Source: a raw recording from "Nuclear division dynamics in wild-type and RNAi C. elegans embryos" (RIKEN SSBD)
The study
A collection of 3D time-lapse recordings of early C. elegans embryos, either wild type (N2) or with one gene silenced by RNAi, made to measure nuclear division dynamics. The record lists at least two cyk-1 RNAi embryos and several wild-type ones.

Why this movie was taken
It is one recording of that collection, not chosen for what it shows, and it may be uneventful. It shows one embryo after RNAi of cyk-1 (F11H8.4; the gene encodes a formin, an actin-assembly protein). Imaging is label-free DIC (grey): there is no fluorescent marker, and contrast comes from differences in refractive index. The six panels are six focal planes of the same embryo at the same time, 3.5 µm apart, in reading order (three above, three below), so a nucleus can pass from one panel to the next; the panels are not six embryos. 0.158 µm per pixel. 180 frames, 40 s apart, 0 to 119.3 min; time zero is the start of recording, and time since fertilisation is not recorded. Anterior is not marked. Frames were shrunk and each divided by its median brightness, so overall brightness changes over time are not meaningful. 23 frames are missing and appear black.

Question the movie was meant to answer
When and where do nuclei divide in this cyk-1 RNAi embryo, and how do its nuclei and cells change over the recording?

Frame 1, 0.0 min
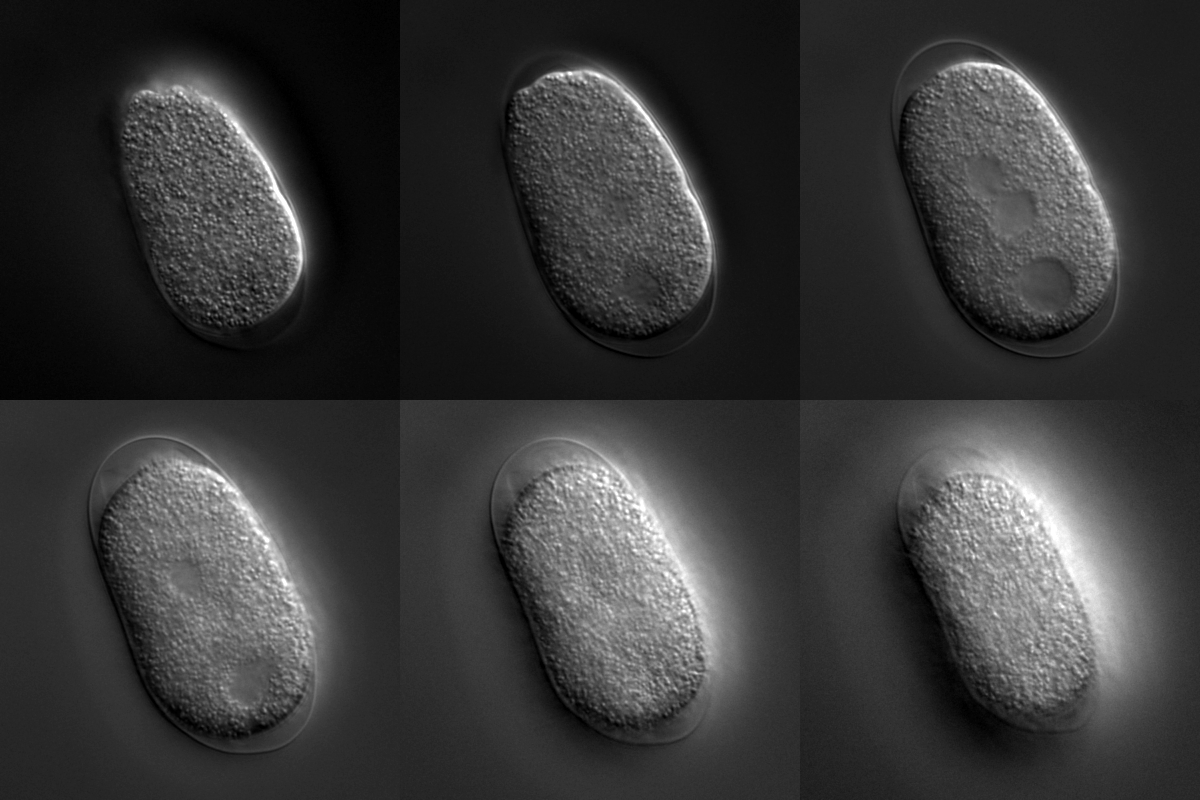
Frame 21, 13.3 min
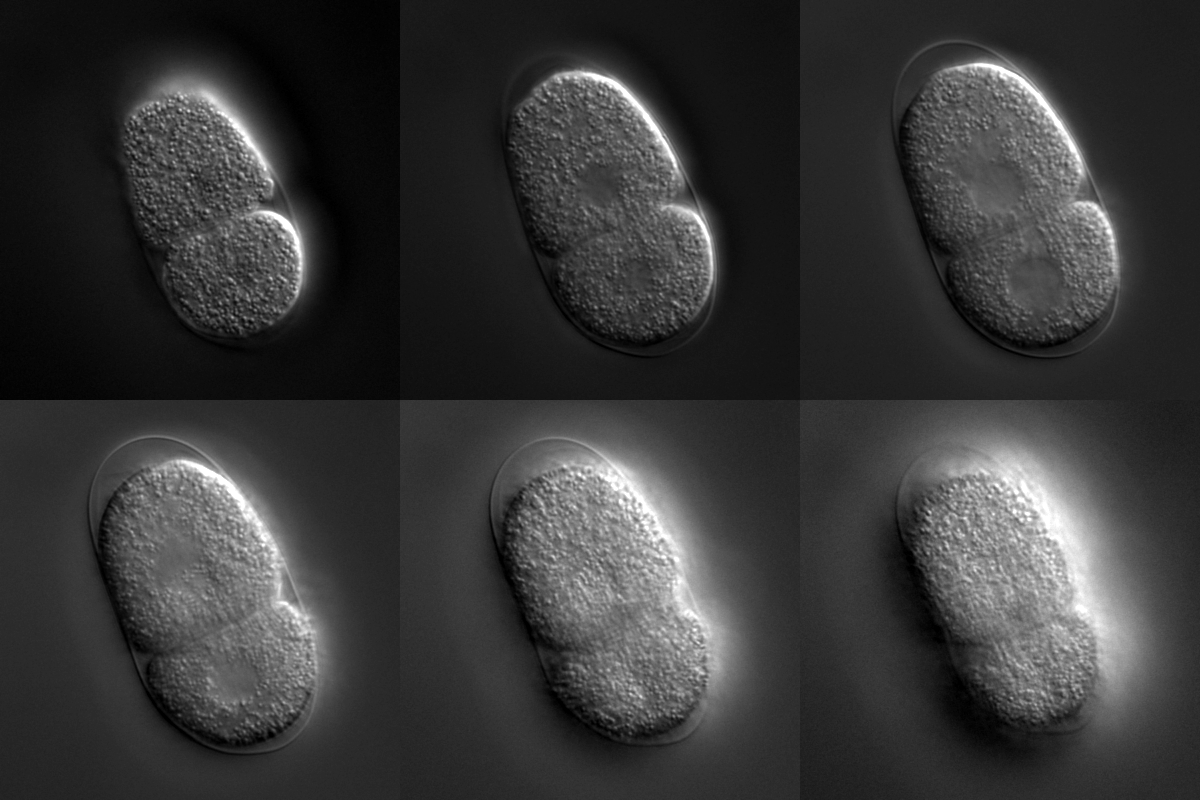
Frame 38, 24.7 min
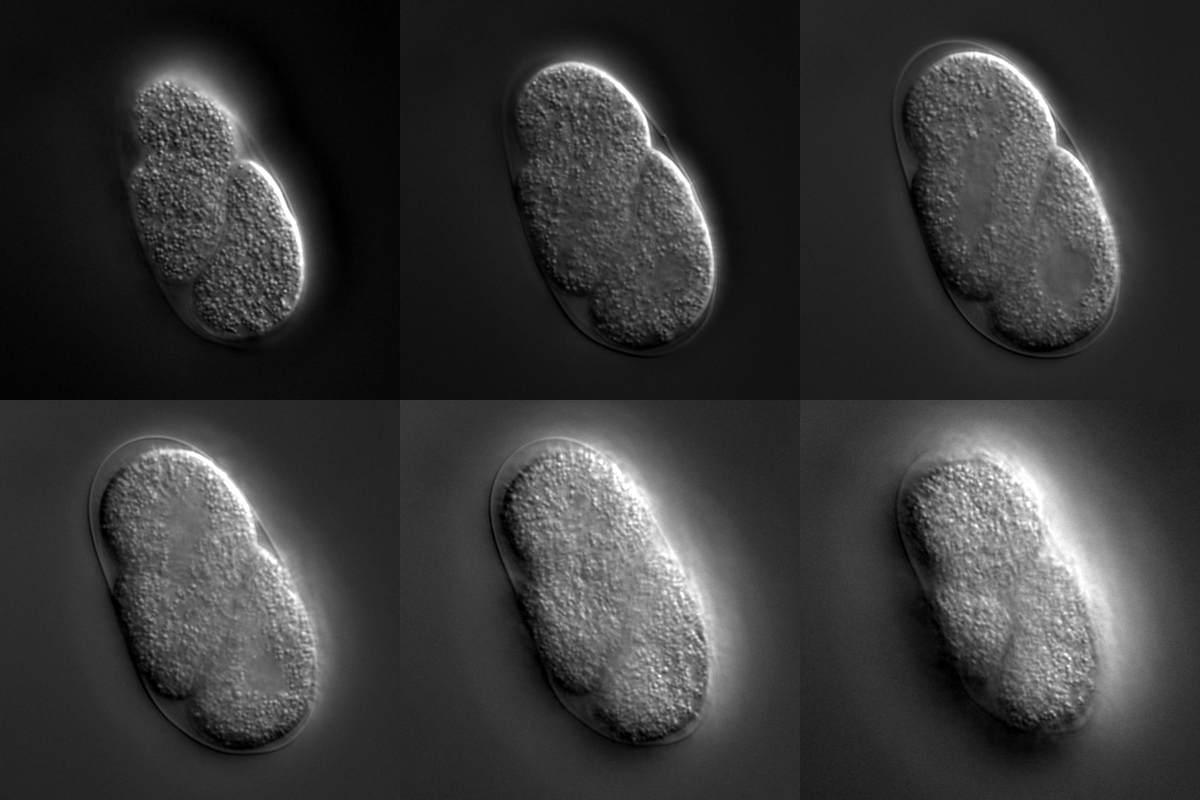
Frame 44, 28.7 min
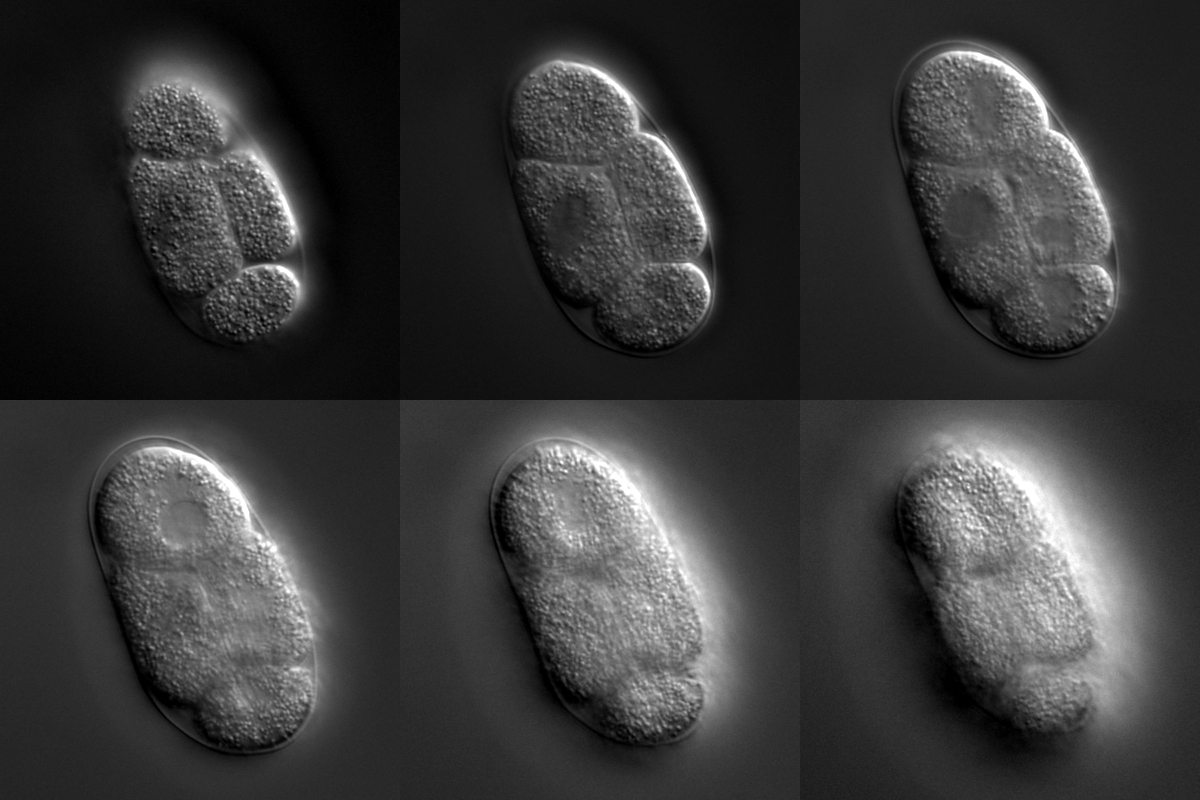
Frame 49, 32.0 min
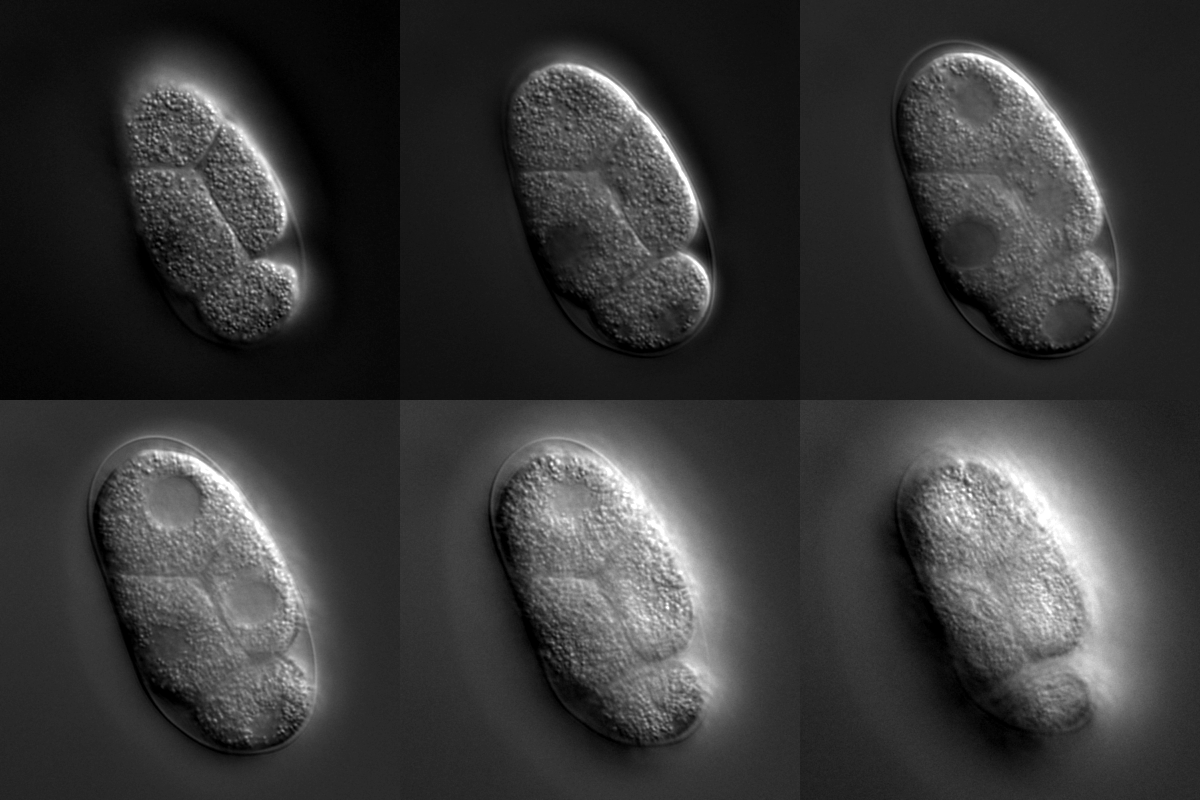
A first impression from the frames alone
Three pronuclei meet, centre and enter one apparently bipolar first mitosis. The zygote starts with one round nucleus near the future posterior pole and two touching round nuclei near mid-embryo. The two travel together to the first by about 1.3 min. All three keep separate outlines until about 6 min, then one elongated clearing and one furrow follow. No polar body is visible under the anterior shell. Known: severe actin loss can block polar-body extrusion. Inference: the embryo kept an extra maternal chromosome set, yet a single pair of sperm centrosomes still gave a bipolar division. The unequal size of the touching pair might reflect unequal chromatin content. The second cyk-1 embryo shows only two pronuclei, so the event is variable.

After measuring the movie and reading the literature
Worm egg divides normally despite a third pronucleus
In one worm egg treated against the actin-assembly gene cyk-1, a third nucleus, possibly egg chromosomes that should have been discarded, trails the egg nucleus to the sperm nucleus, and the egg still divides into two cells with one nucleus each.

A C. elegans zygote should hold two pronuclei, one from the egg and one from the sperm, because the egg discards its spare chromosomes in two polar bodies. One of two cyk-1 RNAi embryos here holds three pronucleus-like bodies; none of four wild types does, although the wild-type films start at or after pronuclear meeting. Label-free films cannot show DNA, meiosis or centrosomes, so the identity of the third body, and any role of cyk-1, is untested.

What is seen is clear. In the first frame a large round nucleus lies near the posterior and two smaller ones touch near mid-embryo. All have the low texture of wild-type pronuclei. The anterior two do not arrive together: the leader reaches the posterior nucleus by 0.7 min and the follower by 1.3 min. The trio centres, keeps three outlines to 5.3 min and mostly loses them at 6.0 min. One elongated clearing and one furrow follow, and each daughter has one round nucleus. Projection or averaging cannot have made this: the three discs lie apart in one raw focal plane in consecutive frames.

No polar body is visible at either end, while candidates are visible in four of the other five embryos. The planes do not cover the whole egg, so a polar body could be missed. Failed extrusion, leaving an extra maternal nucleus, is my leading account at about 65%. Measurements against it matter: in frames 1 and 5 the two small nuclei together have about the volume of the large one, or less, which suits one maternal set split in two (about 27%). Later frames lean the other way, but there the discs overlap. The anterior two-cell nucleus is slightly above the wild-type range and the posterior one is within it, so triploidy is not established.

This kind of event is known. In eggshell-defective gna-2 mutants the unextruded second polar body often migrates to the pronuclei, usually behind the maternal one. Severe actin depletion blocks extrusion, and CYK-1 supports cortical actin. What is left as new is one cyk-1 RNAi instance followed by a normal-looking first division; older papers outside the open archive could already report it, and the source paper was not found.

The other cyk-1 embryo has candidate polar bodies yet fails its first cleavage. The two embryos therefore do not fit one scale of severity, and a sporadic meiotic error remains possible. Filming meiosis with histone and membrane markers after graded cyk-1 RNAi, and counting chromosomes at first metaphase, would decide it.

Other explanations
1. One haploid maternal set split into two nuclei (karyomeres) after meiotic missegregation, about 27%. For: the summed-volume measurements in frames 1 and 5 and the karyomeres reported after severe actin depletion. Against: no polar body seen; the small nuclei keep growing and the sum exceeds the large one by frames 8-9, though overlap weakens that.
2. Two sperm nuclei, about 3%. Against: one bipolar figure only, and both extra discs come from the anterior.
3. A vacuole or yolk-free patch, about 3%. Against: migration to the posterior nucleus, nuclear texture, and loss of outline together with the others.
4. Splice, focus or duplicated-plane artefact, under 2%. Against: three separate positions within a single raw plane (plane 3, frames 1-2).
5. On cause: a sporadic meiotic error unrelated to the knock-down. Not excluded, with 1 of 2 embryos affected and a first cytokinesis that succeeds in the affected one.

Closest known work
Nearest: PMC1635065 (opened by passages). In gna-2(qa705), an eggshell mutant, the second polar body formed but was not extruded in all embryos and often migrated to meet the pronuclei, usually lagging behind the maternal one. Same: a lagging extra nucleus. Differs: other gene, eggshell defect, histone marker; the passages read do not describe a first division with three nuclei. What is left as new is one instance in a cyk-1 RNAi embryo that goes on to a normal-looking two-cell stage.

PMC2323969 (opened): severe actin(RNAi), class IV, fails to extrude polar bodies and loses cytokinesis, with small karyomeres; the text links CYK-1 to cortical microfilaments. Differs: actin, and cytokinesis lost.

PMC7571700 (opened by passages): CLS-2 loss often prevents polar-body extrusion; cites Swan 1998, cyk-1 in a late step of embryonic cytokinesis.

PMC10775986 (opened by passages): failed meiotic expulsion gives aneuploid or polyploid offspring. PMC10569601 and PMC6054530, opened by passages: nothing on extra pronuclei there.

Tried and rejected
Pronuclear volumes as a test of an extra set: came out against it in frames 1 and 5 and weakly for it in frames 8-9; single planes 3.5 µm apart and touching discs make it coarse. Two-cell nuclear size as a ploidy test: anterior nucleus slightly above wild type, posterior overlapping it, n=1 with a 4 px step, and isolated outlying fits (main 80 and 76 px; wild type 72 px) not used. A brute-force circle fit gave no output. A polar body at the posterior end of the main embryo was looked for and not seen. The claim that the anterior pair travels together was dropped.

